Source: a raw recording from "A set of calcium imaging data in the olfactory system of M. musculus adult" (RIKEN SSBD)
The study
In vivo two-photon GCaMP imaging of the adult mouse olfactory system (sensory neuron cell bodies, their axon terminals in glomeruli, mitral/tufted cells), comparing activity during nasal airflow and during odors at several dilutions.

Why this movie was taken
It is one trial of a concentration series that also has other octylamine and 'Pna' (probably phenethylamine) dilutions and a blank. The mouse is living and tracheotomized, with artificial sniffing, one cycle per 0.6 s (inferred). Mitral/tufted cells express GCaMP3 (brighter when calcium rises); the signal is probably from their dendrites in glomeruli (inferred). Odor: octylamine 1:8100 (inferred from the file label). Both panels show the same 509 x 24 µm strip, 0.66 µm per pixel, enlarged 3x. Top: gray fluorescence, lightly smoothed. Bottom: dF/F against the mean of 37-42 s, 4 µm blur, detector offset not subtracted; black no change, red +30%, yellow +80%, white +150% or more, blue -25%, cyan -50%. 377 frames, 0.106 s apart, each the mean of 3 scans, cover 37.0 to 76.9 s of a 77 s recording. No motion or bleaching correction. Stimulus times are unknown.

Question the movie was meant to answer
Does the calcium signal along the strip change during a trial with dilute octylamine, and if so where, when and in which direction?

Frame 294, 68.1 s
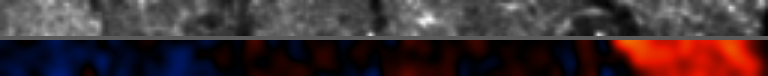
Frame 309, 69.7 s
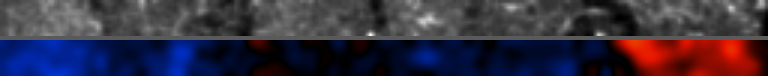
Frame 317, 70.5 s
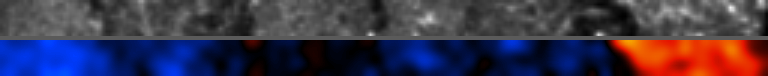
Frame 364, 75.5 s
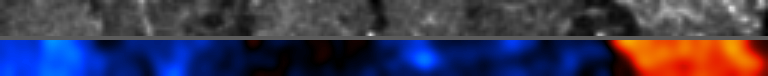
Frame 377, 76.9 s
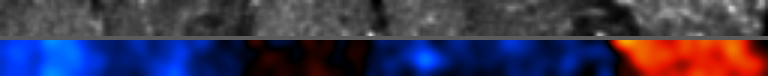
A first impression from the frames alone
The odor-activated tufts brighten when the sniff rhythm stops, while nearly all other tufts dim. Seen: the far domain eases to about +18-20% at 69.7-70.1 s, then climbs to about +36% by 70.5 s and about +45% by 71 s. It stays above +30% to the end inside the same border. The opposite-end tufts fall to about -25% at the same time. From the notes: the far domain darkens to about -18% in the blank and brightens after stronger octylamine, so the gain depends on earlier odor. Inference: the same glomerulus may lose airflow drive and yet gain net excitation. One economical model is octylamine held in mucus or tubing that each clean sniff dilutes, so stopping flow raises receptor occupancy. A rival is release from inhibition by airflow-driven glomeruli. A depth shift is a weaker rival because fine processes remain in place.

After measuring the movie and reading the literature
Smell-activated spot brightens when sniffing stops
In one mouse, the one brain spot that had answered octylamine brightened again when the machine-driven sniffing apparently stopped, in both octylamine trials (2 of 2) and in none of three trials with another odor or no odor; the cause was not tested.

Two things are untested: no flow log shows that sniffing stopped, and no odor sensor or sensory-axon recording can establish the cause. The result rests on one mouse and one trial per condition.

Nasal airflow alone drives many glomeruli here. Their dendritic calcium follows a 0.60 s sniff cycle, which vanishes at about 70.3 s in 5 of 5 movies as the driven regions sink. A stop of artificial sniffing is the obvious reading.

The octylamine-activated domain does the opposite in 2 of 2 octylamine trials: +0.51 to +1.13 at 1:8100 and +0.55 to +1.22 at 1:900. In 3 of 3 other trials the same pixels fall. In the main movie all 25 blocks outside the domain and its border dim; in the 1:900 trial 15 of 25 do and 10 stay within noise. Image shift is at most about 0.4 um in every movie, and the rise map resembles the odor-response map. Averaging, smoothing or excerpting could not give opposite signs side by side. The main trace eases late, so it is not a strict plateau.

Why would losing airflow excite one glomerulus? Only octylamine leaves a large response for eight seconds (+0.68 and +0.53; at most +0.08 in the other trials). Lingering octylamine, reduced by each clean sniff and recovering when flow stops, is the simplest account. In the 1:8100 trial the domain's rhythm before the stop runs against three reference regions (r about -0.6, normally about +0.6), as this predicts. In the 1:900 trial the domain rises another 0.35 after the airflow-driven reference regions are flat, which fits slow odor recovery better than release from their inhibition.

Each of these supports fails in the sister trial: 1:900 has no clear rhythm inversion, and 1:8100 falls by 0.08 over the interval of the slow rise. The stronger odor did not leave more residue. The Pna-driven glomerulus, which keeps no leftover response, changes by only +0.02 and -0.01, so the claim is confined to octylamine in this domain. I give retained odor about 50% and disinhibition about 28%.

The record has no paper text, and the probable source, Iwata et al. 2017, could not be opened. The nearest paper opened, PMC3027679, finds weaker odor responses at lower flow, and PMC5062120 finds shorter responses to intravenous odor when airflow is blocked. What I did not find in print is a gain when clean sniffing ends after odor. The favoured cause is largely odor physics, so interest is moderate. Sensory-axon imaging with an odor sensor and varied stop times would decide.

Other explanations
1. Release from inhibition by airflow-driven glomeruli, on a domain still excited by residual odor or persistent activity (about 0.28, may combine with the main one). For: neighbours dim at the same instant; it also predicts antiphase rhythm; the fast rise in Oca8100 without a later slow rise suits it. Against: the Oca900 slow rise outlasts the fall of measured regions; in Oca900 at 64-70 s regions 128-186 are already at -0.13 and weakly rhythmic, yet the domain stays near +0.53. Unimaged glomeruli could do it.

2. Flow changed regime, or octylamine was re-delivered or drawn back from the line (about 0.10). For: no log. Against: driven regions fall alike in all five trials. Contaminated line air seeping back is a form of the main explanation.

3. Recovery from adaptation or depolarisation block, or intrinsic rebound (about 0.10). For: slow Oca900 rise, less residue after stronger odor. Against: rise starts with loss of rhythm in both trials.

4. Motion, focus, saturation or processing artefact (under 0.02); see observation details.

5. Antiphase rhythm as an ordinary late response to weak residual odor in each sniff: not excluded, phase is ambiguous near 180 deg. It removes the phase evidence but does not itself explain the gain at the stop.

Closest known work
NEAREST OPENED: PMC3027679 (passages): rat mitral/tufted recordings with simulated nasal airflow. Same: flow sets bulb activity, slow rhythm absent with airflow off. Differs: lower flow weakens odor responses; no stop of clean air after odor in the passages read. Left as new: a gain, in a glomerular domain with leftover odor response, when the clean-sniff rhythm ends.

PMC5062120 (passages): blocked nasal airflow shortens sensory responses to intravenous odor; opposite direction.

PMC3578271 (passages): juxtaglomerular OFF responses to odor offset. Here the gain is about 8 s after odor and tied to flow.

PMC7378796 (passages): sniff-locking; cites Iwata et al. 2017. No flow stop after odor in the passages read.

PMC4585128, PMC3398873, PMC6826284 (abstracts only): habituation, flow and frequency, odor deposition; no such gain mentioned.

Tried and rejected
- Motion: rejected in 5 of 5 movies; pure depth change not measurable in one plane.
- Saturation: rejected.
- Chance fluctuation: rejected.
- Full colour-panel decoding: dropped, my assumed colour anchors left sizeable residuals; gray panel used.
- General effect of odor activation: rejected; the Pna-driven glomerulus changes +0.02 and -0.01, with only three tiny block rises in Pna100.
- Rhythm inversion or slow rise as general to octylamine: each 1 of 2.
- Not every region is flat after the stop: 85-122 drifts up +0.06 in both octylamine trials and +0.14 in the blank, so that drift is not octylamine-specific.
- Could not run: flow alignment, odor measurement, sensory-axon imaging, varied stop times, repeats in other mice.

